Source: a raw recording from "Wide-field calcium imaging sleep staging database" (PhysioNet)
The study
A collection of widefield recordings from 12 mice carrying the calcium sensor GCaMP, taken at 16.81 Hz and scored by the authors in 10 s epochs as wake, NREM sleep, REM sleep or artefact. As its name says, the database is for sleep staging.

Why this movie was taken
It is one minute of one recording of mouse Ms9, selected by the people who prepared the movie to hold a change of state if there was one; it may be uneventful. No stimulus or treatment is mentioned. Authors' scores: 0-10 s NREM, 10-30 s awake, 30-50 s NREM, 50-60 s awake. The single grey panel shows the whole dorsal cortex, front apparently up. Grey level is GCaMP signal change: mid-grey baseline, white +3.3%, black -3.3%; outside the brain is also black. One contrast is used throughout. There are 504 frames over 60 s (about 0.12 s each), each the mean of 2 and enlarged 4-fold. Scale is not recorded. Single cells are not resolved. The whole-brain mean appears to have been removed, so signals shared by the whole cortex are hidden and regions can look opposed.

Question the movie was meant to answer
How is calcium signal distributed over the dorsal cortex from moment to moment, and does its pattern differ between epochs scored as NREM sleep and as awake?

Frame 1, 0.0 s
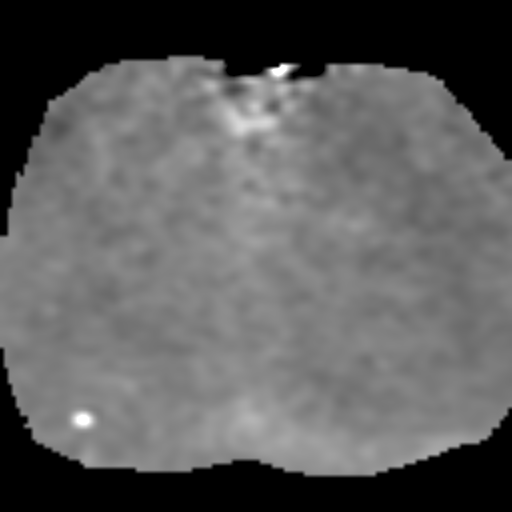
The dorsal cortex of both hemispheres is being filmed through GCaMP, whose fluorescence rises when calcium enters active neurons. Each point pools many cells, including dendrites and axons in the upper layers, so the signal reports population activity. Motor areas lie toward the front, somatosensory cortex laterally, visual cortex at the back and retrosplenial cortex along the posterior midline. Thalamic input, local recurrent circuits and callosal fibres tie these areas together, often making left and right partners co-active. In NREM sleep, known from other work, neurons alternate between depolarised, firing up states and silent down states, producing slow waves that can sweep the cortex; in wakefulness, neuromodulators such as acetylcholine and noradrenaline favour more desynchronised, area-specific activity. The recording asks whether these patterns differ between scored epochs.

The mouse is scored as in NREM, yet most areas sit close to baseline, with only a faint rise around the posterior midline and slightly lower signal in one frontolateral region. The cortex is therefore between strong regional events, or its areas are changing together, which mean removal would hide. The sharp frontal midline patches and the compact posterior spot probably reflect vessels, the window edge or debris rather than neuronal activity. One frame cannot confirm sleep.

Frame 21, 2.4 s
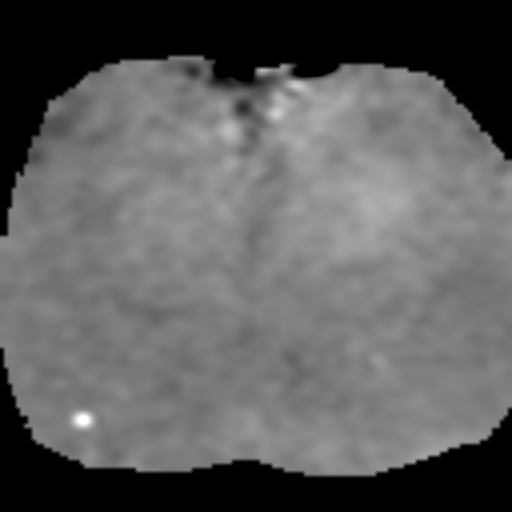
Neurons in the sensorimotor cortex become weakly more active than the cortical average, more clearly in one hemisphere. For the first second the areas stay close to baseline; by 1.6 s a faint rise spans both sides of central cortex, then strengthens into a broad patch at 2.0 s. By 2.4 s it reaches forward and laterally into the previously low frontal territory, with a weaker counterpart across the midline, while the posterior midline loses its small advantage.

This slow, regional rise over about a second could be a small NREM up state recruiting neighbouring columns through local excitation, with callosal fibres or shared thalamic input engaging the opposite side. The forward shift suggests spread, but areas activating in sequence would look similar. The patch reaches only about 0.7% above the cortical average, and mean removal means the posterior decline need not be silencing. The frontal midline patches keep changing without following this rise, which supports a non-neuronal origin.

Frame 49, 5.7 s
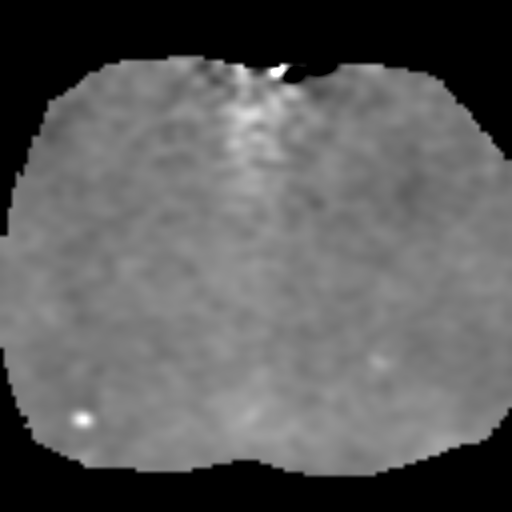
The cortex moves through a series of weak, largely bilateral activity patterns, each lasting about a second or less. The one-sided frontolateral rise fades by about 3.3 s, but medial frontal and central sensorimotor cortex strengthen again on both sides, peaking near 3.6 s at about 0.3-0.6% while both frontolateral areas fall below the average. That central rise is gone by 4.2 s. Lateral, probably somatosensory, cortex is raised on both sides at about 4.0 s, followed by medial frontal and frontolateral, probably motor, cortex at 4.6-5.2 s. By 5.7 s the frontal populations have lost that advantage, and the posterior midline, probably retrosplenial cortex, is raised.

Paired areas rising together fit callosal coupling or shared thalamic drive. Small regional up states could produce this turnover in NREM, but quiet wakefulness can too, and no continuous wavefront crosses the cortex. The frontal midline switches from low to high between 5.1 and 5.7 s; its speckled strip along the sagittal sinus suggests blood-volume change or slight brain movement, though medial frontal activity could contribute.

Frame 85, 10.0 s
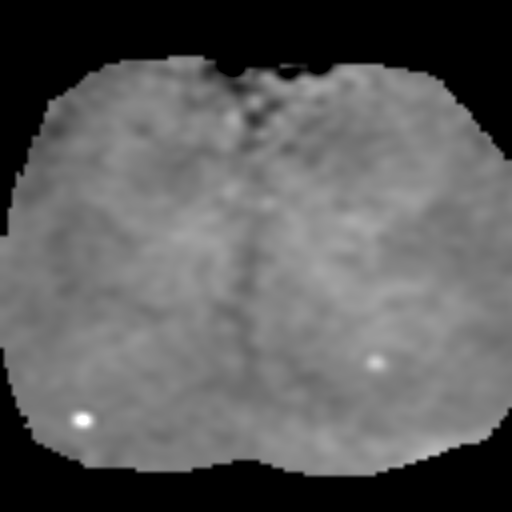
Frontal and more posterior cortex become opposed, and the low activity then moves backward. Frontolateral cortex, probably motor and anterior somatosensory, falls below the cortical average on both sides from about 6.1 s, while central and parietal cortex rise together, peaking at 6.7 s by about 0.4-0.5%. The frontal dip reaches about 0.8% in one hemisphere and lasts about 2 s there, longer than on the other side; the posterior midline is clearly raised at 7.3-7.7 s. By 8.5 s the frontal dip has largely gone and central cortex of that hemisphere is low instead. Central sensorimotor cortex rises on both sides at 9.4 s and again, more strongly, at 10.0 s, reaching back toward parietal cortex.

A local down state passing from frontal to central populations before renewed firing would fit NREM, but mean removal exaggerates opposed areas. The last rise comes as the score turns to awake, so it might be early arousal; similar rises occurred earlier within NREM.

A narrow dark strip now marks the midline as the frontal speckle turns dark again, probably reflecting sinus blood volume or brain movement.

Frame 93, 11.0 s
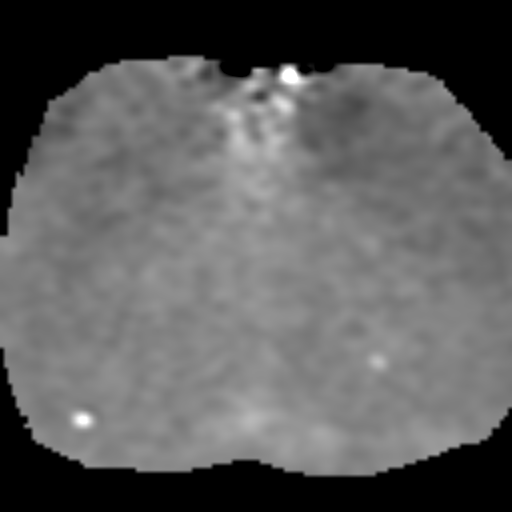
Activity shifts from central sensorimotor cortex toward the midline as the mouse enters the epoch scored awake. The bilateral central rise is clearest at 10.1 s, weakens from 10.5 s and is nearly gone by 11.0 s. Meanwhile both frontolateral areas, probably motor cortex, fall below the cortical average, more deeply in one hemisphere, while medial frontal and posterior midline cortex rise.

Joint medial frontal and retrosplenial activity would fit the midline network described in other mouse work, perhaps engaged through long-range corticocortical connections. The smooth frontal rise reaches behind the speckle, so some of it may be neuronal. However, a similar frontolateral dip with a raised posterior midline appeared during scored NREM, so this pattern does not by itself mark waking, and mean removal may exaggerate the opposition.

The dark midline strip, joined at 10.1 s by a faint side branch resembling a vessel, disappears by 10.4 s. That is fast for activity-driven blood flow, so slight brain movement is more likely.

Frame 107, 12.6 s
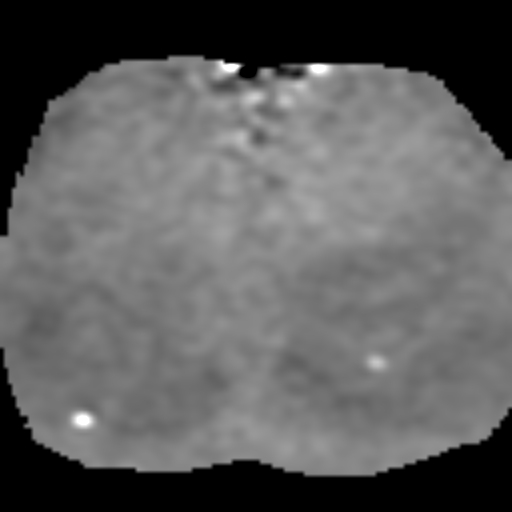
Low activity passes from motor to central cortex, and then the front-back balance reverses. The frontolateral dip has mostly faded by 11.3 s, but central sensorimotor cortex now falls below average on both sides, lowest at about 11.5 s and more deeply in one hemisphere, half a second after the frontolateral minimum. The same frontolateral-then-central order occurred between 6.8 and 8.5 s in scored NREM. Activity above average occupies the medial frontal midline at 11.2-11.6 s, then broadens sideways into frontal cortex on both sides by 12.0-12.6 s. Parietal and probably visual areas fall below average in both hemispheres, while the retrosplenial midline keeps a shrinking rise.

Activity and inactivity spreading through local connections are possible, but a shared thalamic or neuromodulatory input reaching these areas at different times would look similar. Frontal engagement would suit waking, when mice often whisk or shift posture, though no behaviour is recorded here. The posterior fall may partly be the counterpart of the frontal rise after mean removal.

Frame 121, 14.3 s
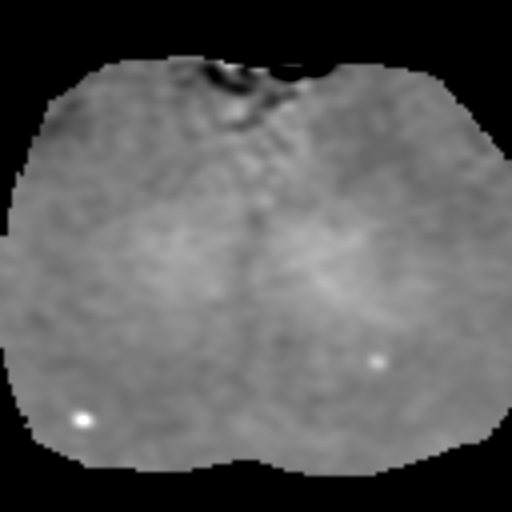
Activity settles into the central sensorimotor cortex of both hemispheres as the frontal advantage is lost. The raised territory flanks the midline from 12.9 s and is clear on both sides at 13.1-13.6 s, still reaching frontolateral motor cortex, more strongly in one hemisphere. It weakens at about 13.9 s, when the posterior midline briefly rises, then central cortex strengthens sharply within about 0.3 s to about 0.8% at 14.3 s, reaching back toward parietal cortex in one hemisphere. Frontolateral motor cortex on that same side falls below average, and the retrosplenial midline loses most of its rise.

The central areas probably include limb and trunk sensorimotor cortex, so body movement or its sensory feedback could drive them together; shared thalamic or callosal input would do the same. A similar bilateral rise straddled the NREM-to-awake boundary at 9.4-10.1 s, so this looks like a recurring network pattern rather than a waking signature.

The dark midline strip returns, and at 13.5 s a curved, vessel-like line crosses the cortex, consistent with slight brain movement, though vessel absorption could contribute.

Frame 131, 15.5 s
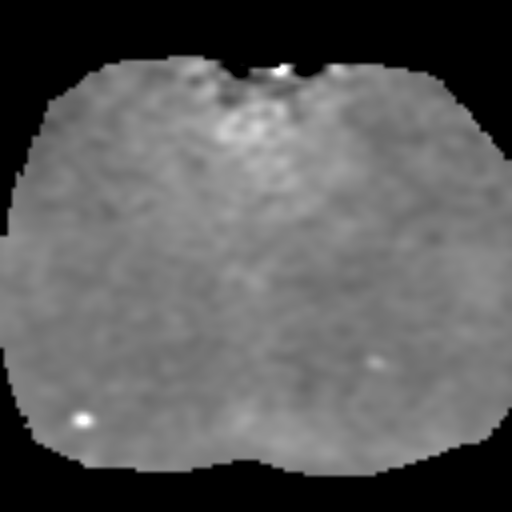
Central sensorimotor cortex loses its activity advantage on both sides, falling by half in about 0.35 s and reaching baseline by about 15.1 s, and the balance shifts to the midline. The posterior midline, probably retrosplenial and adjoining medial visual cortex, regains its rise from about 14.6 s, and the frontolateral dip eases after 14.9 s. Medial frontal cortex then brightens broadly on both sides, peaking at 15.4-15.5 s at about 0.6%, once central cortex has returned to baseline.

A similar order, bilateral central rise and then medial frontal with posterior midline cortex, occurred at 10.1-11.0 s. Long-range corticocortical links or common thalamic input could carry such a repeated handover, but two examples are few, and mean removal could lift the midline as central cortex falls. The bright frontal speckle changes shape between frames, so only the smoother rise around it, which spreads well to both sides, is likely to be neuronal.

The midline strip again vanishes as the central rise fades, so it may partly be the neuron-free sinus between two active sides as well as brain movement.

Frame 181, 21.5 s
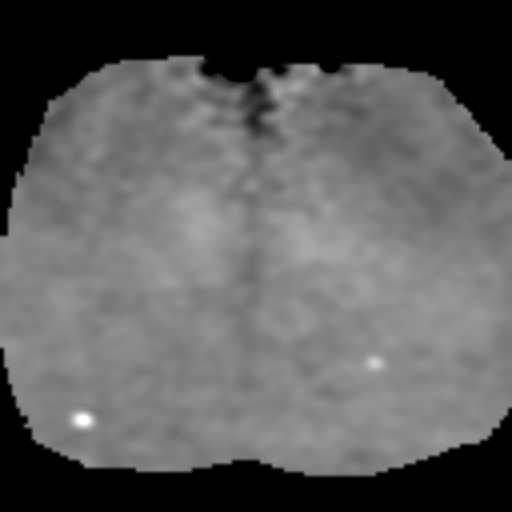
The cortex passes from midline to broad sensorimotor activity with a posterior fall, and then to bilateral central activity. Medial frontal cortex weakens from its 15.4 s peak but stays above average, while the posterior midline loses its rise by 17 s. By 17.8 s frontal and central sensorimotor cortex are broadly raised on both sides, with parietal, lateral and probably visual areas below. Frontolateral cortex returns toward baseline by about 19 s, but the rise persists beside the midline in medial frontal and central cortex. Central cortex then strengthens in both hemispheres from 20.4 s, peaking at 21.4 s, while frontolateral motor cortex dips, more deeply on one side, and lateral, probably somatosensory, cortex rises.

A similar order ran from 11.0 to 14.3 s, so recurrent corticocortical and thalamic circuits may be favouring a few network states. Changing motor or sensory drive during wakefulness could also produce them, and mean removal may exaggerate the opposed areas.

The midline is darkest frontally near 18.6 s, when central cortex on both sides is raised, so an unresponsive sinus flanked by active tissue could explain part of the strip, with vascular change or movement adding to it.

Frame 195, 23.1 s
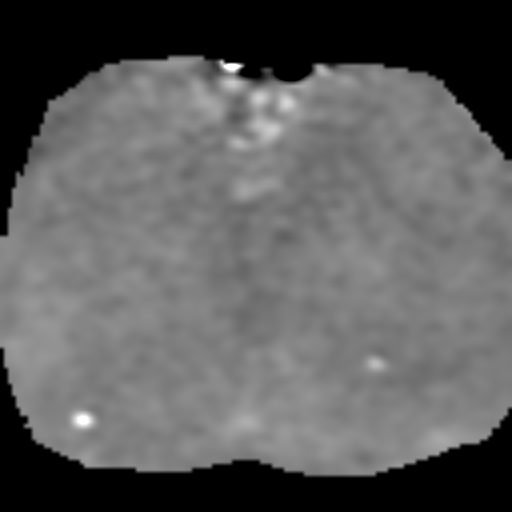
Central sensorimotor cortex loses its bilateral advantage within about half a second: it peaks at 21.4 s, is still raised at 21.7 s, and by 22.0 s only a faint rise remains, gone by 22.6 s. This fall is about as quick as the one after 14.3 s, suggesting that shared input or callosal coupling ends the activity in both hemispheres together, although GCaMP decay blurs the true end of firing.

Lateral, probably somatosensory, cortex was already raised on both sides during the central peak and outlasts it, strengthening further in one hemisphere at 22.4 s. Frontolateral motor cortex dips again in the other hemisphere at 22.3-22.5 s before recovering by 22.9 s. The posterior midline, probably retrosplenial, is modestly raised from about 21.9 s and stronger at 23.1 s. The earlier handover from central cortex straight to the midline is therefore not repeated cleanly; lateral areas share the activity this time, as expected if changing inputs help set the pattern during scored wakefulness.

The frontal midline flips between dark and bright within about 0.2 s, too fast for blood-volume change and favouring brain movement.

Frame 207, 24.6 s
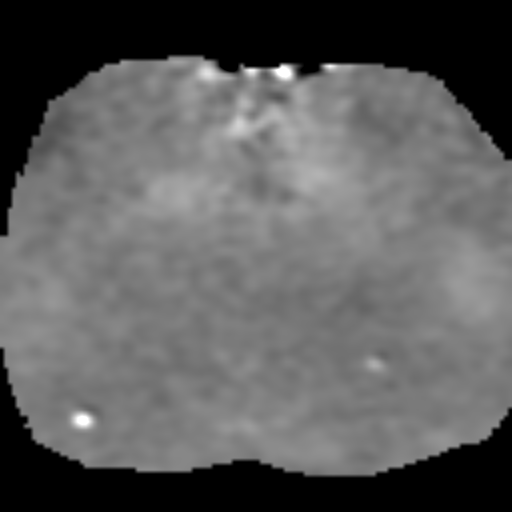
Lateral cortex, probably somatosensory (including whisker or face areas), stays active along with the posterior midline, and motor cortex joins as the midline rise fades. One hemisphere's lateral area has been raised since about 22.4 s; its partner strengthens from 23.6 s and becomes the stronger side by 24.6 s. Probably retrosplenial cortex is raised most at 23.5-24.1 s, while parietal territory dips, more clearly in one hemisphere. By 24.6 s the posterior midline is much weaker, and paired patches have appeared in motor cortex beside the frontal midline within about 0.3 s.

Lateral and motor populations active together would fit sensorimotor coupling, for example during whisking or facial movement in scored wakefulness, but no behaviour is recorded. The motor patches arise without a front travelling from the lateral areas, so long-range corticocortical or shared thalamic input is likelier than local spread. A lateral then medial frontal rise also occurred at 4.0-5.2 s in scored NREM, so this order does not identify waking.

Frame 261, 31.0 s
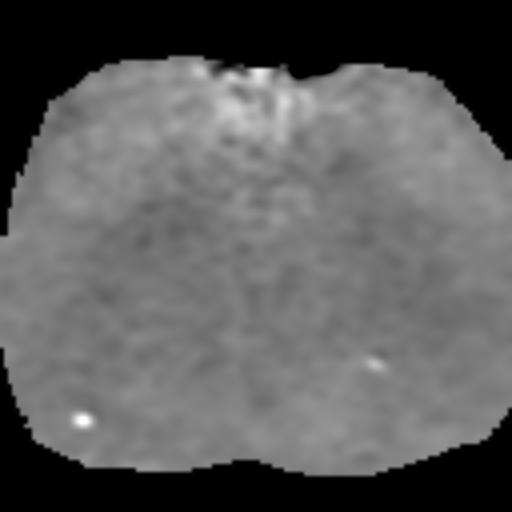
Frontal and central cortex become active together late in the scored awake period, and the central advantage reverses as the score returns to NREM. The paired motor patches persist at 25.6 s, more strongly in one hemisphere, and at 26.7-27.3 s frontal cortex is raised on both sides while central and parietal cortex are below average. Central cortex recovers from 27.4 s, first in one hemisphere. At 28.8-29.5 s medial frontal, frontolateral and central cortex are all raised on both sides, by up to about 0.6-0.7%, above a low parietal belt; this strong front-back opposition fades by 29.9 s. Central activity thus follows the frontal rise, but a second frontal rise accompanies it, so this is only a partial repeat of the order seen at 12.6-14.3 s.

From 30.6 s a band along the front of both hemispheres rises, and by 31.0 s central cortex is below average. Central neurons may be in a local down state, with shared thalamic or callosal input coordinating both hemispheres. However, mean removal could create the dip, and one weak pattern cannot confirm sleep onset. The speckled frontal midline rise remains unreliable.

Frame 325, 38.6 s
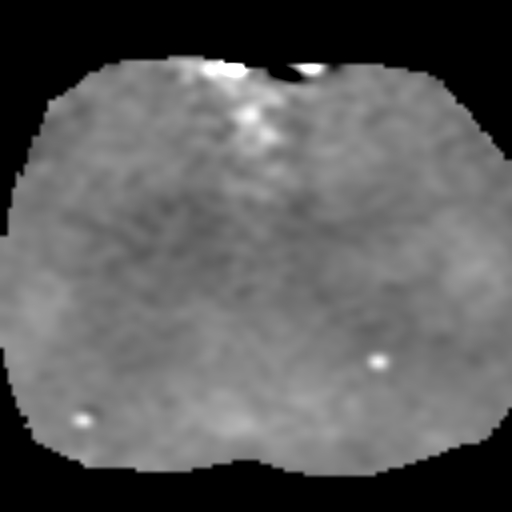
Central sensorimotor cortex falls below the cortical average and lateral and posterior areas take over, after a last one-sided central rise. The frontal band peaks on both sides at 31.3-31.7 s with central and parietal cortex low, then gives way within about 0.7 s to central activity in one hemisphere at 32.4 s, again weaker at 33.5 s. Frontolateral cortex dips at 33.8 s, more deeply on that side. A sustained central deficit begins near 34 s in the other hemisphere and becomes bilateral at 35.7-36.8 s and 38.2-39.3 s; between those times the first hemisphere returns almost to baseline. Lateral cortex, probably somatosensory, stays raised on both sides, as do posterior areas, probably visual and retrosplenial.

The deficit lasts over 4 s in one hemisphere, too long for one typical down state, while its partner's briefer dips could be separate ones. Reduced motor drive during scored NREM, or repeated unresolved down states, could contribute, but mean removal may exaggerate the deficit.

At 36.4-37.2 s a motor patch in one hemisphere joins the lateral rise, much as at 24.6 s in scored wakefulness. That pairing therefore does not separate the states; the prolonged central deficit might.

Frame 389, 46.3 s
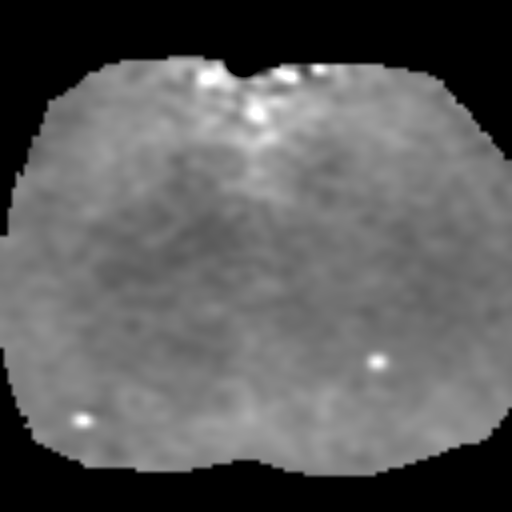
Central sensorimotor cortex stays below the cortical average, extending the deficit that began near 34 s to about 12 s in one hemisphere, all within scored NREM. Its partner repeatedly returns to baseline, at about 41.8 and 42.9 s, but even then low activity persists slightly further forward. At 43.2-44.3 s the deficit becomes deep in both hemispheres, about 0.8%, its centre sliding from motor territory back into central cortex over roughly a second. It then eases, remaining clearer in one hemisphere at 46.3 s. Posterior cortex, probably visual and retrosplenial, stays raised. Lateral cortex holds its rise on one side but falls below average on the other from about 43 s, so the pattern becomes lopsided.

This waxing and waning suggests a sustained bias with faster changes on top, perhaps reduced motor and sensory drive plus shared thalamic or callosal coordination of down states. Blood volume, known from other work to rise in mouse NREM (PMC7758068), could also absorb fluorescence, and mean removal may exaggerate the dip.

At 43.8-45.0 s the midline and a thin vessel-like line look brighter than the flanking cortex, the reverse of the dark strip during central activity. This strengthens the idea that neuron-free vessels stand out as nearby cortex changes, although movement remains possible.

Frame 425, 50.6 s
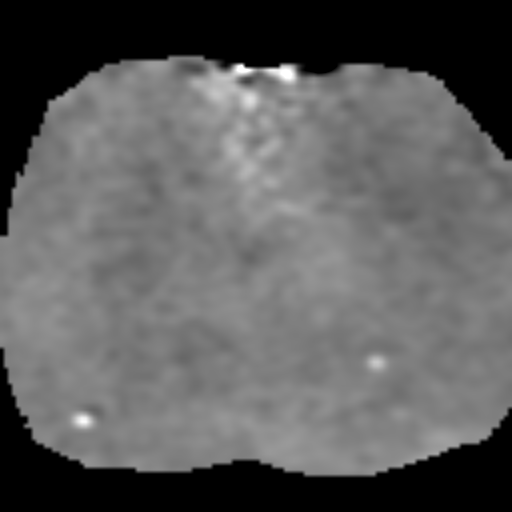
Central sensorimotor cortex partly recovers from its long deficit as the score turns from NREM to awake. It stays below the cortical average through 49.1 s, when the dip is again deep on both sides; frontolateral cortex, probably motor, is modestly raised on both sides just before, at 48.7-48.9 s. From 49.5 s the dip eases, unevenly: by 50.2-50.6 s central cortex of one hemisphere is at or just above baseline, while the other is still low. Frontolateral cortex on the recovered side falls sharply by 50.6 s, and the posterior visual and retrosplenial advantage shrinks at about 50 s. The lateral area that had been low on that side also returns briefly toward baseline.

Arousal could restore this balance through noradrenaline and acetylcholine, or through returning motor and sensory drive. A blood-volume change could contribute, and mean removal links the opposing shifts. The deficit has lasted about 16 s in the slower hemisphere and less continuously in the other, and it eases near the scored boundary, which fits a link to this NREM bout. However, the first NREM epoch contained central rises, so it is not a dependable sleep marker.

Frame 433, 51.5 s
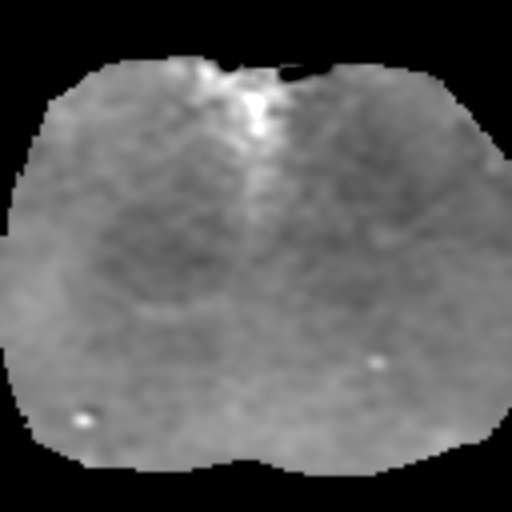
Central sensorimotor cortex falls deeply below average on both sides just after the score turns to awake, so the recovery in one hemisphere lasted under a second and the other never fully recovered. The fall is faint at 50.7-50.9 s and reaches about 0.6% by 51.5 s. In one hemisphere the low activity is deepest further forward, in frontolateral motor cortex; in the other it is centred further back, in central cortex. Posterior cortex, probably visual and retrosplenial, regains its advantage from 50.9 s, and lateral cortex is raised in one hemisphere.

A down state lingering through gradual arousal could explain this, and a 10 s score cannot time waking precisely. A medial frontal-retrosplenial pattern like that at 11.0 s is another possibility, since a frontolateral dip also accompanied it. The frontal midline signal strengthens over about 0.6 s into a narrow band. Its smooth tail may include medial motor activity, but its course along the sinus, with vessel-like lines appearing beside the dimmed cortex, suggests blood-volume change or movement contributes.

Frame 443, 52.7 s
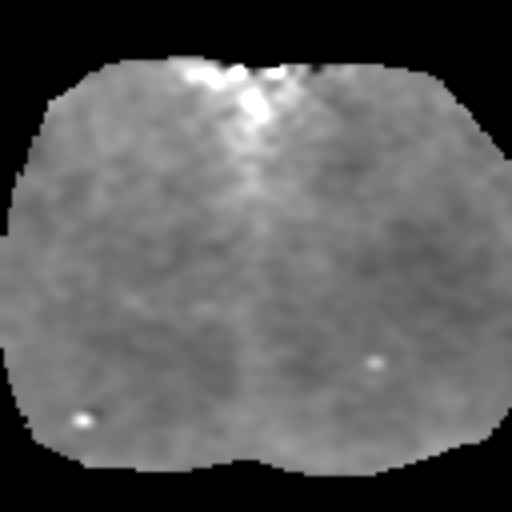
The low-activity territory moves backward through the cortex over about a second: motor cortex recovers while central, then parietal and lateral areas lose activity. In one hemisphere the trough is centred in frontolateral cortex until 51.6 s, in central sensorimotor cortex at 51.8-52.3 s, and in lateral, probably somatosensory, cortex by 52.7 s. In the other it stays central until about 52.3 s, and a separate parietal trough then outlasts it. By 52.7 s the central dip is shallow on both sides, and the visual-retrosplenial and opposite lateral advantages have shrunk.

A down state travelling from front to back would fit this order; in other work, slow waves crossing the cortex are a hallmark of NREM but also occur in resting wakefulness (PMC5401891). Neighbouring areas switching in turn under thalamic or arousal-related input would look similar, and mean removal can distort the trough's shape. Frontolateral dips at 6.8 and 11.0 s, in NREM and near the first waking boundary, were also followed by central dips.

Vessel-like lines hold their place while flanking cortex is dim and fade as the central dip eases, which fits neuron-free vessels better than irregular movement. The bright frontal midline remains unreliable.

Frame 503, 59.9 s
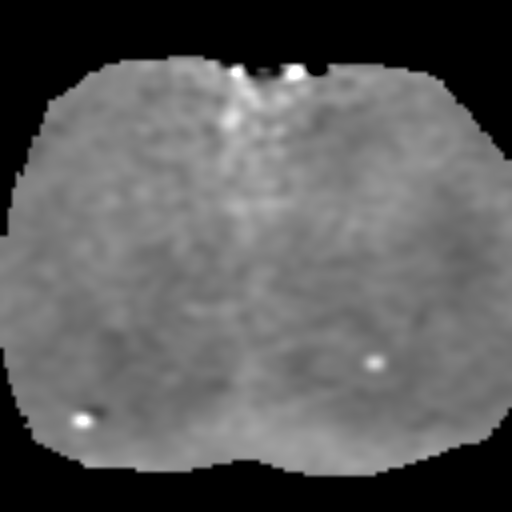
The cortex settles into weak, shallow patterns for the rest of the scored awake epoch, with activity biased toward the midline. Medial frontal, probably secondary motor, and retrosplenial cortex are raised at 53.9 s, while most other areas lie near or just below average. At 57-58 s the earlier pattern returns weakly: frontolateral cortex dips in one hemisphere by about 0.4-0.5%, retrosplenial cortex rises, and central then parietal cortex dip slightly afterward. By 59.5 s frontal cortex is raised on both sides, with parietal cortex low. Lateral, probably somatosensory, cortex of one hemisphere stays low throughout, as it has since about 44 s in NREM, so this imbalance is not tied to waking.

The deep bilateral central deficit does not return, so arousal may have lifted it. No strong bilateral central rise follows either; central cortex stays within about 0.3% of average.

Across the minute, only the long central deficit was largely confined to NREM, and only to its second bout. Frontolateral changes of either direction tended to reappear in central cortex about 0.8 s later in both states, so this order does not mark waking. With shared activity removed, global slow waves that might separate the states better would be hidden.

